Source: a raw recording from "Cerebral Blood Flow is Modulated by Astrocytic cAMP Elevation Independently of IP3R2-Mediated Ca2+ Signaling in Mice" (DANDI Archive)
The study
The authors express bPAC, a bacterial enzyme that makes cAMP under blue light, in mouse cortical astrocytes and ask whether raised astrocyte cAMP changes vessel diameter, and whether this needs calcium release through IP3R2. Control mice, IP3R2 knockouts, startle and whisker stimulation serve as comparisons.

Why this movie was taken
It is one of many recordings of bPAC and control mice, not chosen for what it shows. Male, 11 weeks, ketamine-xylazine anaesthesia; somatosensory cortex from above, one-photon macroscope. The file's subject field names an Itpr2 (IP3R2) mutant line; the caption does not give IP3R2 genotype, so this is unsure. Albumin-mScarlet labels plasma: vessels are bright, astrocytes and cAMP are not shown. Left: fluorescence. Right: smoothed change from the first 18 s, -5% black to +5% white; bright lines along both walls mean widening, dark lines narrowing, one of each movement. Blue light 18.9-19.1 s, about one frame; its leak can alter brightness. Excerpt of 0-119.2 s, 150 frames, 0.8 s apart, each averaging four raw frames. Sideways shifts were corrected and broad brightness changes divided out, so overall brightness is uninformative. Scale not recorded.

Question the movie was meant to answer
Does the diameter of surface vessels change after the blue-light pulse, and if so in which vessels, in which direction and when?

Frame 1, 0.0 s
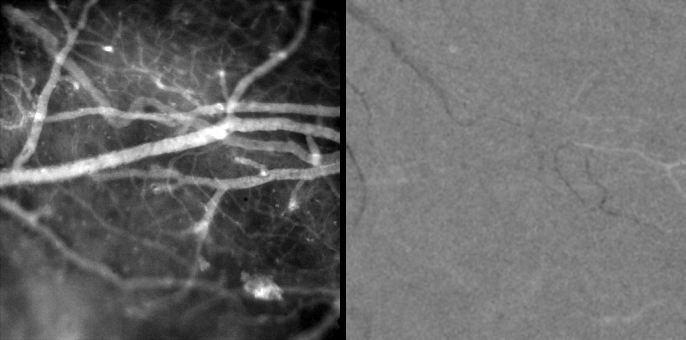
The cortical surface circulation is at rest here, before the light pulse, and albumin-mScarlet in the plasma outlines the lumens of pial vessels and finer branches beneath them. The thick trunk and the branches joined to it form one sharply outlined tree and are probably arterial. The dimmer vessel that passes beneath it, a diagonal segment, a winding segment and a stretch beyond the crowded confluence where the two trees cross, may be a vein. Flow direction isn't visible, so both identities are provisional.

Pial arterioles are wrapped in contractile smooth muscle that sets their calibre through calcium and myosin activity, while veins have thin walls and change diameter mostly passively. Astrocytes, unlabelled here, meet vessels through endfeet and the glia limitans, and can release vasoactive signals. Blue light will make bPAC produce cAMP in the astrocytes, testing whether this alone changes vessel tone and whether it depends on IP3R2, the main calcium-release channel of their endoplasmic reticulum.

The blood is not perfectly uniform even at rest. The diagonal and a thin tortuous side branch carry single dark lines, and the stretch beyond the confluence a single bright one. Without paired wall lines, changing red-cell and plasma content explains these better than a change in calibre. Any response must exceed this background.

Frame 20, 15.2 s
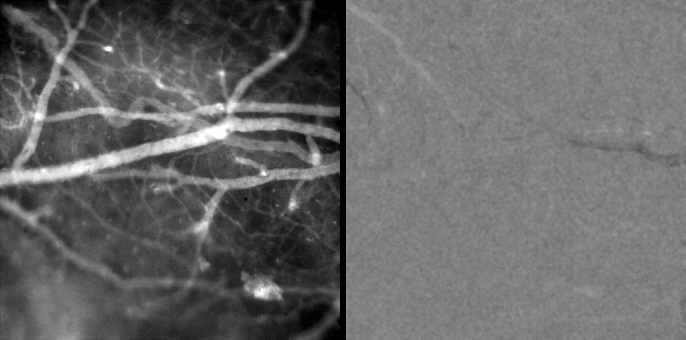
Before any blue light, the probable arterial tree already fluctuates a little on its own. Its mean calibre rises by about 1% near 3 s, falls by about 1% between 8 and 11 s, when paired dark wall lines run along the trunk and its branches, and is back slightly above baseline at 12.8 s before returning to rest at 15.2 s. Both walls move together across the whole tree, so rhythmic calcium and myosin activity in smooth muscle is the likely cause. In other anaesthetised mice spontaneous vasomotion of this kind, near 0.1 Hz, occurs in arterioles but not venules (PMC10942987).

The crossing vessel behaves differently. Its diagonal goes from dark to bright by 8 s, dark again near 12.8 s and bright at 14.4 s, while the stretch beyond the confluence flips between dark and bright within single frames. The tortuous side branch is dark through about 8 s and bright from 10.4 to 12.8 s. No paired wall lines accompany these swings, so this is probably a vein whose tributaries deliver blood of changing plasma content. A bPAC response must exceed the roughly 1% swing of the arterial tree.

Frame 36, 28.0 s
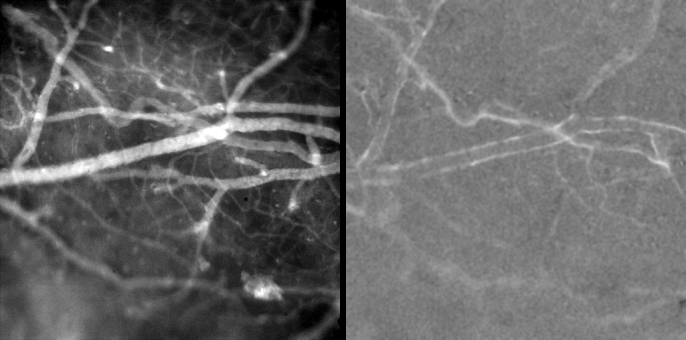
The arterial tree dilates, and by 28.0 s, about 9 s after the pulse, it is the widest it has been. Paired bright wall lines run along the trunk, its branches and a short connecting segment near the far end. The first rise begins before light, with the tree about 1% wider at 17.6 s. It reaches 2% at 20.8 s, nearly vanishes at 23.2 s, then builds again from about 25 s to 2.6% by 28.0 s. The right-hand branches and the short connecting segment widen most, the latter by about 6%. Smooth muscle is probably losing tone across the tree at once.

The second rise is more than twice the largest excursion before the pulse. Astrocyte cAMP leading to smooth-muscle relaxation would fit a delay of a few seconds, but nothing here reports cAMP, and because the first rise preceded the light, a spontaneous swing may contribute.

The vein and its side venules also vary. The tortuous venule and its neighbour are bright from about 21.6 to 24.0 s while the vein is dark in places. By 28.0 s the vein is bright along most of its length, as plasma-rich blood fills it. These are not paired wall lines, so they don't mark dilation.

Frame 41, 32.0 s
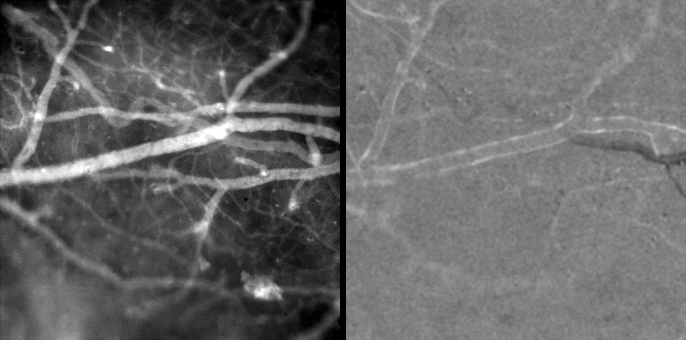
The arterial dilation holds and grows slightly. The trunk's paired bright wall lines persist in every frame from 28.0 to 32.0 s and extend into the left branch, the upper and right branches and the short connecting segment. Mean calibre reaches about 3% above baseline at 32.0 s, with the right branch near 4%. Smooth-muscle relaxation across the whole tree is the likeliest cause, 13 s after light. A blurred vessel near the edge of the field brightens along with it and is probably an out-of-focus part of the arterial circulation. The dilation has outlasted anything in the baseline, though one unusually large vasomotor swing could still look like this.

The probable vein goes from bright to dark in order along its course: the stretch beyond the confluence at 29.6 s, the winding segment at 30.4 s and the diagonal at 31.2 s. A slug of red-cell-rich blood replacing plasma-rich blood explains this sequence, and gives the likely direction of flow, toward the diagonal. A constricting wave would darken both edges, and no such paired lines are seen.

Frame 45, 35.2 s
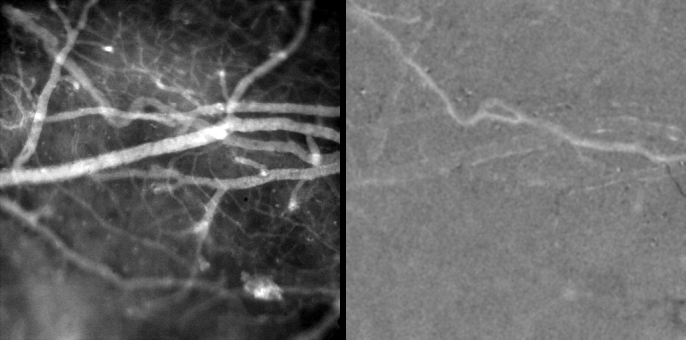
The arterial dilation begins to subside. The tree stays near 3% above baseline through 32.8 s, then falls to about 1% by 35.2 s, about 16 s after light, as the paired bright wall lines thin first in the upper branch and trunk. Smooth muscle is probably regaining tone. A rise of about 10 s followed by this fall suits a transient response or a slow vasomotor swing.

Meanwhile the probable vein switches from red-cell-rich to plasma-rich blood. It is dark along most of its length at 32.8 to 33.6 s, while the tortuous side venule brightens toward its junction and a second side venule brightens too. Brightness has appeared in the winding segment at 34.4 s while the diagonal is still dark, and it fills the vessel from the stretch beyond the confluence to the diagonal by 35.2 s, when both side venules have faded. Plasma-rich blood released from these tributaries into the larger vein would produce this order. No wall lines accompany it, so the change tells us about blood content and flow, not about venous tone.

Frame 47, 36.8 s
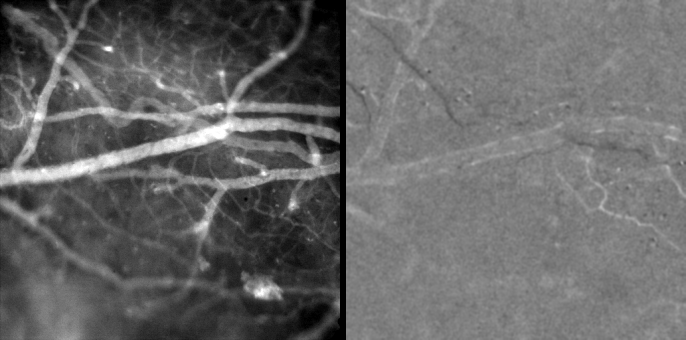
The arterial tree pauses in its recovery and widens slightly again. Its calibre goes from about 1% above baseline at 35.2 s to nearly 2% at 36.8 s, with the trunk's outer outline and left branch bright again, although the lower edge of the trunk near the confluence is dark, suggesting a small displacement on top. Smooth muscle has therefore not yet fully regained its resting tone 18 s after light, although this rebound is no larger than ordinary measurement and vasomotor variation added together.

In the probable vein, the plasma-rich slug washes out within 1.6 s. A dark lane enters the stretch beyond the confluence at 36.0 s, while the diagonal is still faintly bright, and the diagonal itself carries a dark lane by 36.8 s. The tortuous side venule brightens at its far end at 36.0 s and is bright to its junction at 36.8 s, so a new plasma-rich supply is arriving as the larger vein carries red-cell-rich blood. Tributaries fed from different capillary beds, with different haematocrit, would alternate in this way.

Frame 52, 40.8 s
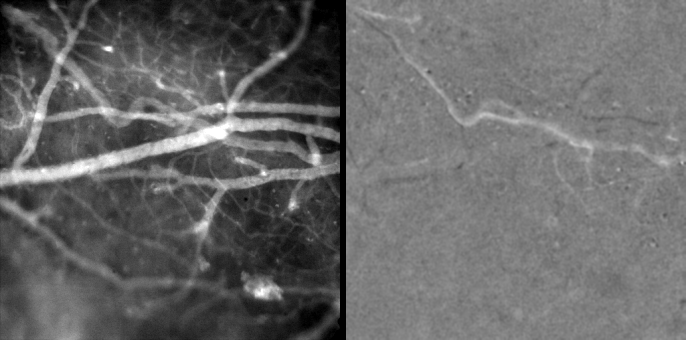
The arterial dilation ends. The tree is still slightly wide at 37.6 s, then falls below baseline by 39.2 s and stays near it at 40.8 s, about 22 s after light. The trunk's bright wall lines disappear, and faint dark lines appear along the upper and right branches and the short connecting segment. Smooth muscle has probably returned to resting tone. Counted from its rise near 25 s, the wide period lasted roughly 12 s.

The probable vein receives plasma-rich blood in two attempts. A bright stream is in the stretch beyond the confluence at 37.6 s and reaches the winding segment at 38.4 s, but darker blood already follows and the diagonal stays dark. A stronger stream refills the stretch at 40.0 s and reaches the winding segment and diagonal by 40.8 s. The tortuous side venule is bright to its junction through 40.0 s and fades as the larger vein brightens, so it probably contributes plasma to this stream. Travel along the vessel, without paired wall lines, favours carried blood over a wave of relaxation, although at 0.8 s sampling the speed is not resolved.

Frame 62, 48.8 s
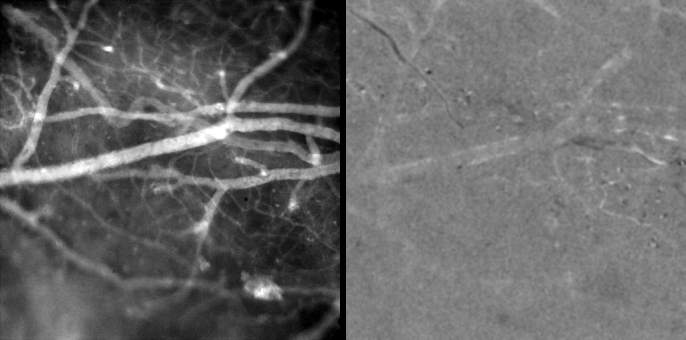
The arterial tree hovers near its resting calibre, with two small widenings. Its paired wall lines brighten at 42.4 s, when it is about 1% wide, fade through 44 to 47 s, and return at 48.0 to 48.8 s, reaching just under 2%. Only the second slightly exceeds what the tree did before light, so ordinary vasomotion in smooth muscle explains these better than a renewed response 30 s after the pulse.

The probable vein carries plasma-rich blood along its whole visible course through 42.4 s, then clears. A dark, red-cell-rich stream occupies the stretch beyond the confluence at 44.8 s while the diagonal has barely changed, and the diagonal darkens a frame later, at 45.6 s. A stronger dark stream enters the same stretch at 47.2 to 48.0 s, and by 48.8 s a bright lane lies beside it and the diagonal carries a thin dark lane. This again fits blood moving toward the diagonal. The tortuous side venule stays bright near its junction from about 43 to 47 s through these swings, so another tributary must be supplying the red-cell-rich blood.

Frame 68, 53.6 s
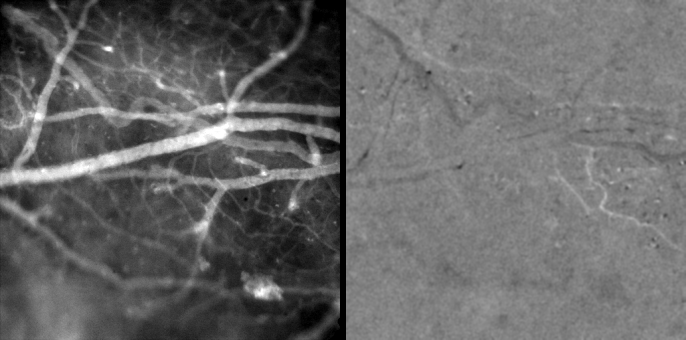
The arterial tree goes from slightly wide to slightly narrow. It is about 1% above baseline from 49.6 to 50.4 s, near rest through 52.8 s, and at 53.6 s, about 35 s after light, faint paired dark wall lines appear on the left and right branches and part of the trunk. Smooth muscle is probably beginning to contract, though the mean narrowing, under 1%, is still within the range seen before light, so only its persistence will show whether it matters.

The probable vein passes one plasma-rich slug and then a red-cell-rich one. Brightness fills the stretch beyond the confluence by 50.4 s and the winding segment and diagonal at 51.2 s, when the far end is already losing it. Darkness follows along the same route, from the far end at 52.0 s to the full length by 52.8 s. The tortuous side venule is bright to its junction at 49.6 s, just before the larger vein brightens, fades by 51.2 s, and brightens again from its far end at 52.8 s to its junction at 53.6 s. It is therefore probably a tributary, delivering plasma-rich blood ahead of each bright slug.

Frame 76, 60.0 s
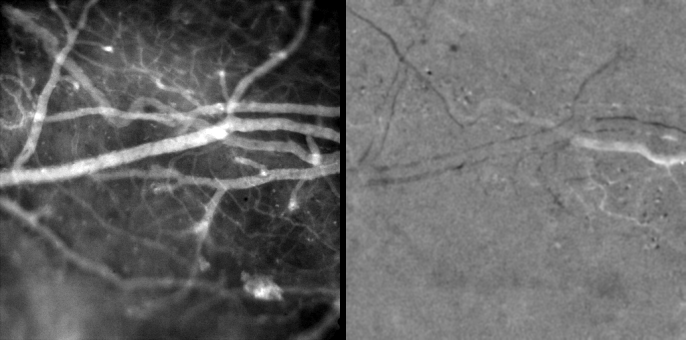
The probable arterial tree has narrowed along both walls. Paired dark lines run along the trunk and its connected branches from 54.4 s, when the mean calibre is about 2% below baseline. They weaken to about 1% at 58.4 to 59.2 s and deepen again to just over 2% at 60.0 s. Smooth muscle contraction is probable. This comes about 35 to 41 s after light and follows the earlier dilation, so it could be the later phase of one response; calcium signals in astrocytes can lead to dilation or constriction in other preparations (PMC4023041). Neither cAMP nor calcium is reported here, and spontaneous vasomotion remains an alternative.

The probable vein shows shifting plasma more clearly than before. At 56.0 s a narrow bright lane enters from a small branch at the far end and runs inside the lumen, reaching the confluence by 56.8 s and the winding segment by 57.6 s, while the diagonal carries a thin dark lane. Unmixed lanes downstream of a junction suggest tributaries delivering blood of different haematocrit. The full-width brightening at 60.0 s, which follows renewed brightening of that branch, fits a plasma-rich bolus better than wall relaxation.

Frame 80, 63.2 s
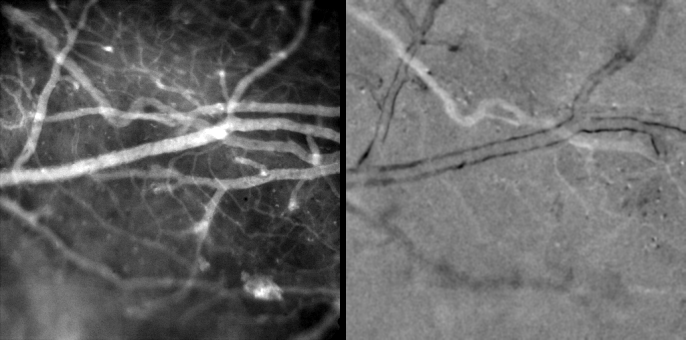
The probable arterial tree narrows together, more strongly than at any time so far. The trunk's paired dark wall lines are faint through 61.6 s, sharpen at 62.4 s and deepen by 63.2 s, along with those of its connected branches. Mean calibre drops from about 2% below baseline to about 5% in two frames, and the short connecting segment near the far end narrows most, by about 11%. Smooth muscle contraction across the network is probable. A focus shift is less likely, since the neighbouring vein lacks matching dark edges. About 44 s after light, this could be a delayed response or a large vasomotor swing; persistence will help decide.

In the probable vein, brightness moves from the stretch beyond the confluence into the winding segment at 60.8 s and the diagonal by 61.6 s, then fades first in that initial stretch. This supports a plasma-rich bolus carried by flow. The tortuous branch brightens to its junction by 62.4 s and then fades, consistent with a draining venule adding plasma to it.

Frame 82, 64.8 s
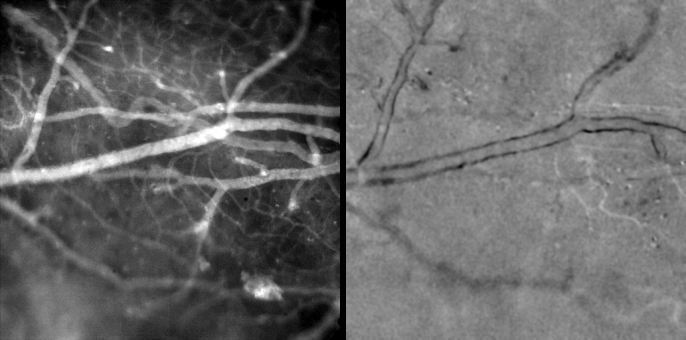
The probable arterial tree holds its narrowing and tightens slightly. The trunk's paired dark wall lines become more continuous by 64.8 s, as do those of its connected branches, with the mean calibre about 6% below baseline and the short connecting segment still about 10% narrower. Sustained smooth muscle contraction is the likeliest cause. Holding steady while the neighbouring vein changes makes a shared optical effect less likely, but about 46 s after light, one long vasomotor swing is still possible.

In the probable vein, the plasma-rich bolus washes out. The winding segment is nearly back to baseline at 64.0 s while the far part of the diagonal is still bright, and both are at baseline by 64.8 s. This clearing toward the diagonal, with no wall lines left behind, favours transit of blood over wall relaxation. The tortuous venule brightens again, so another plasma-rich stream may be coming.

A blurred vessel elsewhere darkens across its width together with the arterial tree. It also brightened when the tree dilated, so it is probably an out-of-focus arterial branch that is constricting too, although defocus hides its walls.

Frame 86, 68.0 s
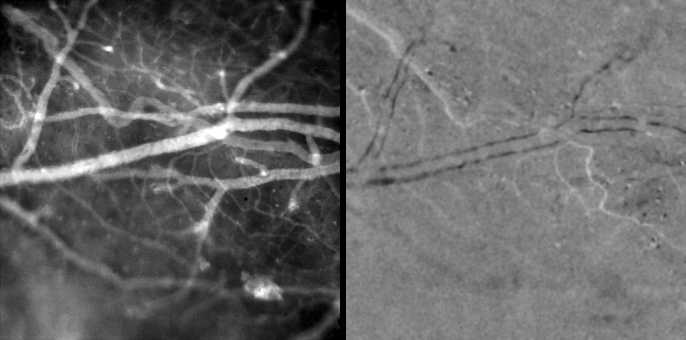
The probable arterial tree begins to relax. Its paired dark wall lines stay strong through 65.6 s, then weaken by 68.0 s in the trunk and upper branches, while the short connecting segment fades by 67.2 s and has almost lost its lines by 68.0 s. Recovery is uneven: at 68.0 s the connecting segment keeps about a fifth of its peak narrowing and the right branches about two fifths, but the trunk still about 70%. Smooth muscle is probably releasing its contraction first in the smaller segments, and the tree as a whole remains 3 to 4% narrow about 49 s after light. A slow rise and partial fall suit either a delayed response or a long vasomotor swing.

In the probable vein, a second side venule is bright up to its junction at 66.4 s. A one-sided bright stream then fills the stretch to the confluence at 67.2 s, and is gone by 68.0 s as the diagonal brightens across its width. That order strongly supports carried plasma rather than wall relaxation. Fine venules in several places brighten together, perhaps because reduced arterial inflow lowers red-cell content downstream. The blurred dark vessel recovers in step with the arterial tree, supporting the idea that it is part of it.

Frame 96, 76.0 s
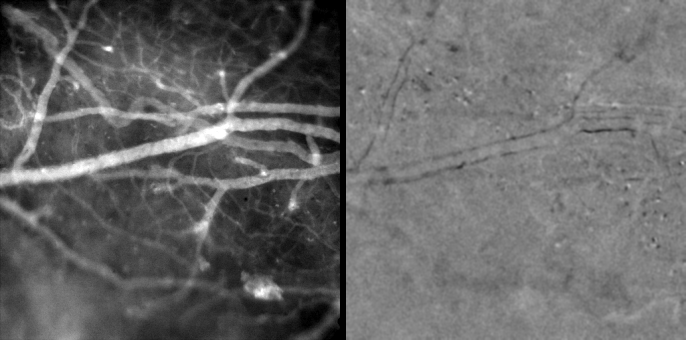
The probable arterial tree keeps relaxing, but slowly and incompletely. The trunk's paired dark wall lines thin between 68.0 and 70.4 s, then change little, so some narrowing persists at 76.0 s, about 57 s after light. Smooth muscle is probably losing tone gradually. More than 20 s of narrowing outlasts the earlier brief swings, which makes a delayed response more plausible, though slow vasomotion is not excluded and this recording alone cannot assign the cause to cAMP. Near the confluence the trunk now keeps mainly one dark wall, and the branch beyond it has one much stronger line than the other, so slight displacement probably adds to what looks like narrowing there.

The probable vein behaves independently: its diagonal loses the plasma-rich blood by 70.4 s, and the diagonal and winding segments are darker than baseline at 73.6 s, consistent with more red cells arriving. The tortuous venule brightens from its far end at 70.4 s to its junction by 74.4 s, then clears by 76.0 s, another plasma transit rather than dilation.

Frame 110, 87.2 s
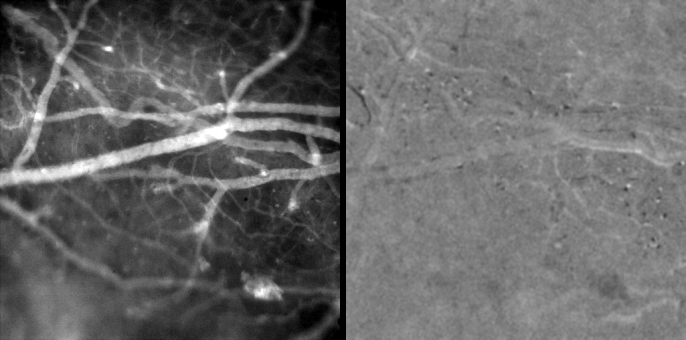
The probable arterial tree almost completes its relaxation, but not smoothly. The trunk's paired dark wall lines and those of its upper branch are firm again at 80.0 s, persist more weakly through 85.6 s, and are nearly gone by 87.2 s, about 68 s after light. Smooth muscle is probably returning to resting tone; any cAMP-related signal or slow vasomotor swing could have driven this rise and fall of more than 20 s. The branch beyond the confluence keeps its one strong dark wall through 85.6 s, then loses most of it, so its persistence was not displacement alone, though displacement may have contributed.

The probable vein again carries unmixed plasma. A thin bright lane hugs one wall beyond the confluence at 81.6 s, and brightness fills that stretch and reaches the winding segment and diagonal by 83.2 s. The tortuous venule and its neighbour brighten at 85.6 s, and a stronger wall-hugging lane follows at 87.2 s. One-sided lanes indicate laminar delivery, not widening.

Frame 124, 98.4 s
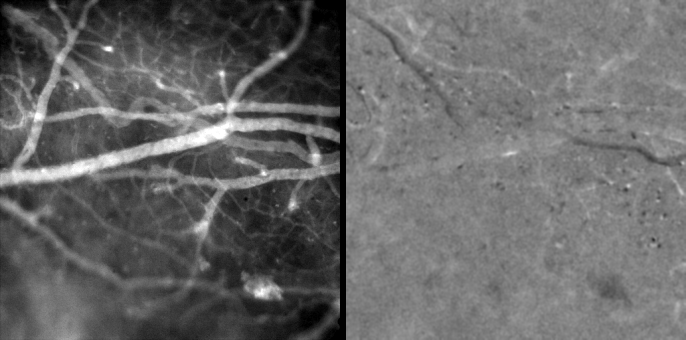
The probable arterial tree contracts again slightly and briefly, then returns to resting calibre. The trunk's paired dark wall lines reappear faintly at 91.2 s, are clearest around 94 s, when they extend into the connected branches, and are gone by 98.4 s, when the tree is about 1% wider than baseline. Smooth muscle probably contracted and relaxed within about 7 s. The dip is only a little over 1%, no deeper than the spontaneous one 8 to 11 s into the recording, before light, so it belongs to the ordinary background and says little about the much larger narrowing near 65 s. By about 79 s after light, no net narrowing remains.

The probable vein alternates blood streams. Plasma-rich brightness fills the stretch beyond the confluence at 91.2 s and the winding segment and diagonal by 92.8 s. The diagonal is dark at 94.4 s, and a strong one-sided dark lane fills the initial stretch at 98.4 s, probably red-cell-rich inflow. The second side venule stays bright then, so another tributary must dominate. Its parent's darkness is therefore not good evidence of constriction.

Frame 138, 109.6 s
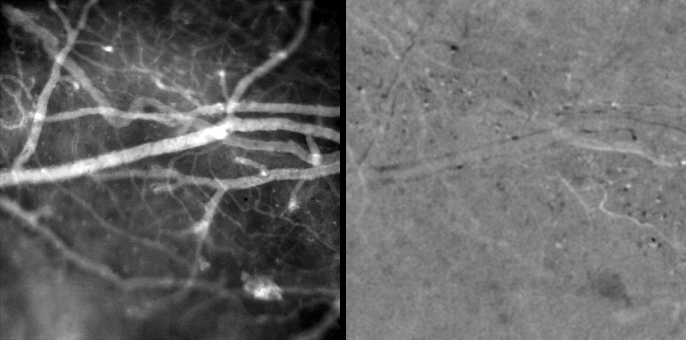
The probable arterial tree stays at or slightly above resting calibre for about 10 s, then narrows a little again. Its trunk has no clear paired dark wall lines through 108.0 s, and near 101.6 s the tree is about 1% wide. By 109.6 s, about 91 s after light, dark lines run along much of the trunk and into branches at both ends, with a mean narrowing near 1%. This is about the size of the swings before the pulse, so slow vasomotion driven by smooth muscle is the simplest reading. The lines appear within 1.6 s, so a brief movement could contribute until they persist.

In the probable vein, a one-sided dark lane beyond the confluence fades at 102.4 s, re-forms by 105.6 s, then thins at 108.0 s as a bright stream enters beside it and fills the stretch by 109.6 s. The tortuous venule itself switches from dark at 100.0 s to bright at 109.6 s. Alternating red-cell-rich and plasma-rich tributary flow explains this better than wall movement.

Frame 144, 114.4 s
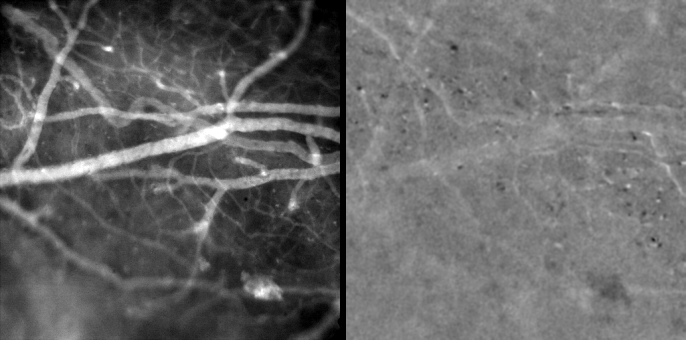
The probable arterial tree tightens briefly and then reverses into a slight widening. The trunk's paired dark wall lines deepen and reach its upper branches at 110.4 s, when it is under 2% narrow, thin at 111.2 s and are almost gone by 112.8 s. At 113.6 to 114.4 s the trunk and branches become about 1 to 1.6% wider than baseline, with both walls moving outward, so this is slight dilation and not only more plasma signal. A full swing of about 3% in 4 s shows smooth muscle still fluctuating. About 95 s after light, no sustained calibre change is visible.

In the probable vein, plasma-rich blood again passes downstream. The tortuous venule is bright to its junction at 110.4 s, when the far diagonal still carries brightness from the previous stream. A new one reaches the winding segment at 111.2 s and fills the diagonal by 112.0 s, then most of it clears by 112.8 s. The venule itself turns dark at 112.0 s, probably with red-cell-rich blood. At 114.4 s a small far-end branch brightens and a thin wall-hugging lane appears beyond it, suggesting the next plasma stream.

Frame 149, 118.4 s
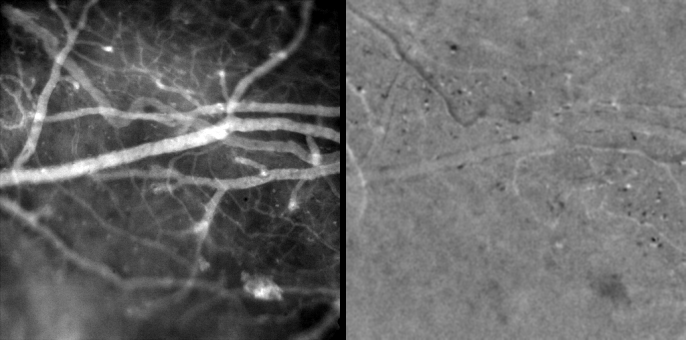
A red-cell-rich stream probably sweeps through the vein, strong evidence that its brightness tracks blood content rather than calibre. The diagonal still carries faint plasma-rich blood at 116.0 s. A dark lane fills the stretch beyond the confluence and reaches the winding segment by 117.6 s, then occupies the winding segment and diagonal at 118.4 s, when bright plasma already follows behind it along one wall. A contraction wave could also travel, but this rapid replacement favours flow. The tortuous venule is bright only in its far part at 118.4 s, so it has not yet supplied this plasma; another tributary probably has.

The probable arterial tree finishes its slight dilation, which peaks near 2% at 115.2 s, and thin dark wall lines return at 117.6 to 118.4 s with under 1% narrowing, within the range seen before light. This is ordinary vasomotion with perhaps a little displacement. About 99 s after light, no sustained calibre change is evident. The dilation at about 25 to 37 s and the narrowing from 54 to 87 s remain the two departures that clearly exceed the baseline.

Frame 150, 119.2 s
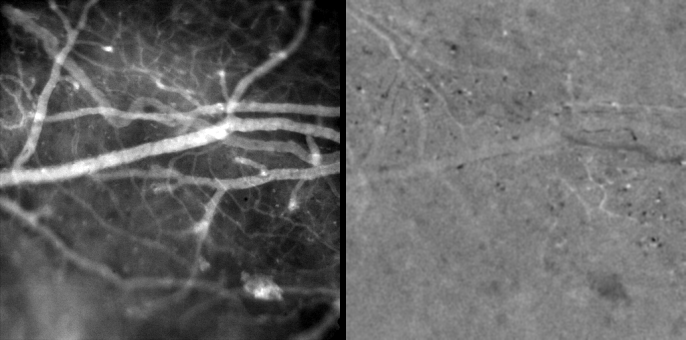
The probable vein exchanges its blood again within one frame. Plasma-rich blood that lay along one wall beyond the confluence at 118.4 s has been replaced there by a dark, probably red-cell-rich lane, while the diagonal switches from dark to carrying thin bright streams. The reversal in both segments fits alternating blood carried toward the diagonal, though at 0.8 s sampling the transit itself isn't resolved. The fine curved venule feeding the vein loses its brightness, while the tortuous venule becomes bright up to near its junction, consistent with shifting tributary supply.

The probable arterial trunk has little left of its dark wall lines and the tree as a whole is within 1% of its starting calibre, so the slight narrowing at 118.4 s has not grown. About 100 s after light, the recording ends without a sustained calibre change. The dilation near 25 to 37 s and the slower, larger narrowing from 54 to 87 s are the candidate responses, each reversed by now; neither cAMP nor IP3R2 involvement can be judged here.

